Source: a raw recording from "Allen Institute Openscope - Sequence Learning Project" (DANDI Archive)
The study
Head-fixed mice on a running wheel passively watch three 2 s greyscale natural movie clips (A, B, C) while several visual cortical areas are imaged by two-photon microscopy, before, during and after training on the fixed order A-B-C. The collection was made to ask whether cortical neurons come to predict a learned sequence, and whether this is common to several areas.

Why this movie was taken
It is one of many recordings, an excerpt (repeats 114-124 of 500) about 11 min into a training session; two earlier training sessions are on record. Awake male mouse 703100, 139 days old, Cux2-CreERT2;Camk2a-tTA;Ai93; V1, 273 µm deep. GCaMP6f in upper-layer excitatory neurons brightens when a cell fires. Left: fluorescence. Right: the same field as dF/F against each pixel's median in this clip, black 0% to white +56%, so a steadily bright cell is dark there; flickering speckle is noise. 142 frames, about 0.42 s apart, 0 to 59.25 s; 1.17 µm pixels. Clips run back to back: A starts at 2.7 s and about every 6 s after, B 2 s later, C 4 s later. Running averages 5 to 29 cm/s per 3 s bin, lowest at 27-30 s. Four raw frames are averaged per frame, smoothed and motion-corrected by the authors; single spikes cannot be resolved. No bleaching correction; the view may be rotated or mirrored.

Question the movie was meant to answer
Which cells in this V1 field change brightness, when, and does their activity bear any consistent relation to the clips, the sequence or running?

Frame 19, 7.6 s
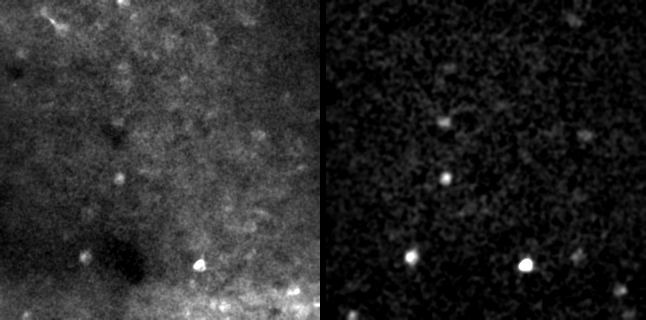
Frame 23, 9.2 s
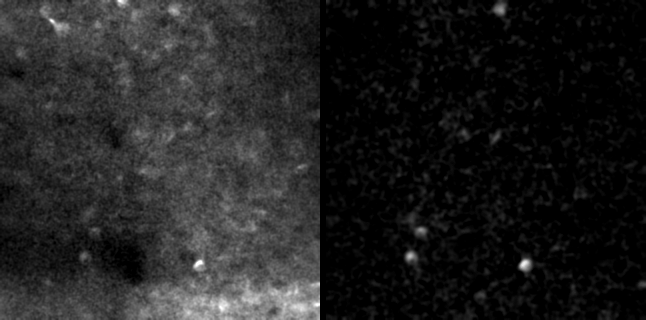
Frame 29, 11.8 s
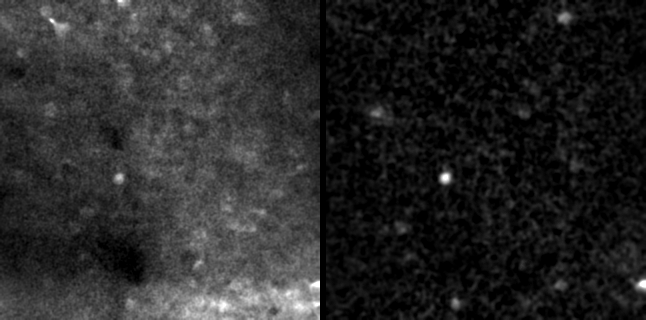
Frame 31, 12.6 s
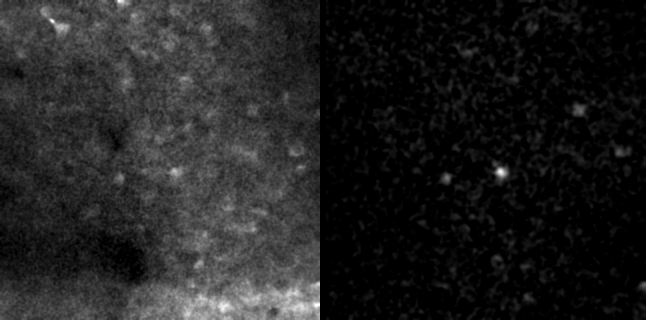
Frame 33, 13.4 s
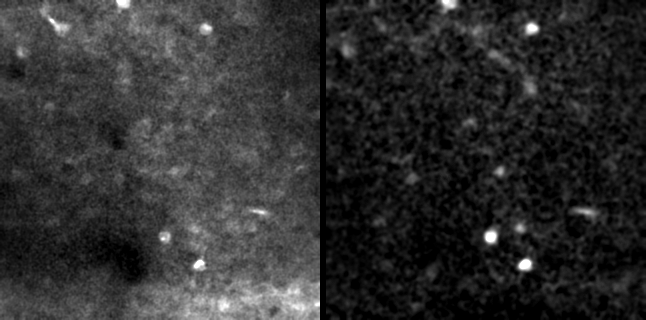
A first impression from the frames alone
A B-onset cell keeps a weaker signal 0.5-0.9 s into A, near its phase in the random-order session. Frames: the soma rises around eight of ten B onsets, misses two in a row (10.7 and 16.7 s), then follows all seven from 22.7 s. Notes and frames also place weaker activity of this cell at 9.2, 21.4 and faintly 33.6 s, about 0.5, 0.7 and 0.9 s into A. The summary reports that the soma at this position fired 0.4-0.9 s into A in the random-order recording and never at B. Inference: the earlier A response may persist weakly while a stronger signal has formed at the A-B change. That would suggest an added or shifted field rather than a different cell. Knowledge: visual cortical neurons can change their responses with sequence exposure. Alternatives are two overlapping cells at slightly different depths, edge motion, or slow A-evoked firing that only crosses threshold near B.

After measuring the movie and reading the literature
One visual neuron carries two movie responses
A mouse visual-cortex cell that fired about 0.7 s into movie A in 6 of 8 showings before training fired mainly as movie B began (8 of 10) six days later, and still fired at the old moment in A in 4 of 10; it looks like one cell with two timed responses of changed strength, and nothing here shows that learning the order caused it.

A neuron in visual cortex can respond at more than one moment of a movie. The question was whether a cell that now fires as clip B begins still carries the response it had to clip A before training, and whether that is one cell.

What cannot be tested comes first. The cause is open: no B without A after training, one A-to-B transition before it (silent at both A and B), and no usable view of the first training session, where the field matches at only r=0.49. All counts are for one cell, chosen as the most reliable in the field, in one-minute excerpts.

The activity is real. The soma rises at 8 of 10 B onsets and at 4 of 10 A clips, near 9.2-10.1, 21.4, 33.4 and 57.4 s; none of 9 C clips evokes it and no frame above 12% lies elsewhere. A-phase activity exceeds rotations of the trace with B masked (p=0.0002), and still does without its two largest events (p=0.02). By count alone A against C misses significance (p=0.087). Two A events are as large as ordinary B events, so A is less reliable rather than uniformly weaker.

Both phases share one footprint (r=0.974, centroids 0.12 px apart), though the two weakest A events match less well. Motion is below half a pixel. An exactly stacked cell remains possible.

In the random-order session six days earlier the same soma (field match r=0.83) answered 6 of 8 A clips and no B above 10%. The rise in B is significant at 10-20% thresholds (p=0.007) but not at 8% (p=0.12), because of two faint bumps, one off-centre. A fell in amplitude (p=0.03), not significantly in count (p=0.19). A onset was 0.70 s then and 0.66 s later: the old response stayed in place and did not slide towards B.

The simplest account is two fixed-time episodes with separately changing gain, as known for V1 during repeated movies (PMC8397750; PMC8397766). What is new is only that the episodes lie in clips that became neighbours. Sequence exposure can also move activity towards element onsets (PMC10849505), so learning is neither excluded nor shown. Of the three cells reliable in both movies, two changed preferred clip, which hints that change is ordinary, on too few cells to say.

Processing is an unlikely source: averaging four frames blurs timing by 0.42 s and prevents any claim of anticipation, smoothing cannot separate stacked cells, and dF/F uses each clip's own median. Excerpting is the larger risk: one minute of each session could exaggerate the difference, and the full 500 repeats would decide. No publication of this dataset was found.

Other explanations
1. Training created a learned A-B transition response. About 12%. For: B is large only in the fixed-order movie (8 of 10 v 0 of 6). Against: A timing did not move, a faint B response may pre-exist, and there is no untrained control.
2. Immediate context: the cell responds to B only when A precedes it, without learning. About 20%, can coexist with the best explanation. Random-order Bs follow grey or C in 5 of 6; the one A-to-B (56.8 s) gave 3%, but A also failed there.
3. Two overlapping cells. About 8%. Against: footprint r=0.974, same shape across sessions. For: the weak A events match less well (r 0.71, 0.76), which noise may explain. An exactly stacked cell is not excluded.
4. Edge motion. Under 3%. Shift is at most 0.4 px, r 0.21 or less with the trace.
5. Slow A-evoked firing crossing threshold near B. Under 3%. The trace falls to about 5% or lower before B, and 5 of 8 B responses follow no clear A response.
6. Response to the end of A. Under 10%. In the random session A into grey (2) or C (2) gives 6% or less; a later-arising one is not excluded.
7. Running. Unlikely but not excluded as a gain factor: rho 0.45, p 0.19 for A and 0.60, p 0.07 for B, n=10, 3 s bins.
8. Anticipation of B. Cannot tell: B onset is 0.08 to 0.20 s after B or -0.08 to 0.04 s, by frame-time convention. Similarly early clip-locked cells occur in other training movies, including a first session.

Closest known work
Nearest: PMC8397750 (opened, passages on episodes and Fig. 2): mouse V1 neurons watching repeated natural movies carry several precisely timed episodes; timing is stable over weeks, and gains change differently for episodes of one neuron. Same: one neuron, two episodes, fixed timing, differing gain. Differs: weeks not days, repeated identical clips, no change from random to fixed order. Left as new: only an example in which the two episodes lie in clips that became neighbours in a fixed order (n=1 cell).
PMC8397766 (opened, passages): single V1 cells gain and lose individual movie response peaks across sessions; captions of Figs 1f and 2b describe such cells. Differs: no sequence manipulation.
PMC10849505 (opened): ABCD grating exposure moves population peak times in V1 layer 2/3 towards element onsets and just before transitions (Fig. 5 caption). Differs: gratings, 250 ms elements, population result.
PMC11499870 (abstract only): experience can bias drift direction in V1. Differs: orientation tuning and goggles.

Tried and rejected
Edge motion, display clipping (white only in the two frames of the 34.9 s event) and neuropil: rejected. Chance overlap with another active soma across sessions: about 0.005 expected within 1.5 px for 73 active peaks, assuming even spacing. Laterally displaced second cell: rejected at image resolution. Trade-off between A and B within cycles (rho 0.16, p 0.65): none. Matching into rec_16015620, including a local search: uninformative, focus differs. Anticipation from sub-frame onset: cannot be decided. Field-wide switching: of 125 ROIs only 3 respond to some clip in at least 40% of showings in both movies; 2 of 3 change preferred clip (this one, and 126,76 from A to C), 1 keeps C. Too few to call switching special or rare. The first motion run failed on a library argument and was redone.

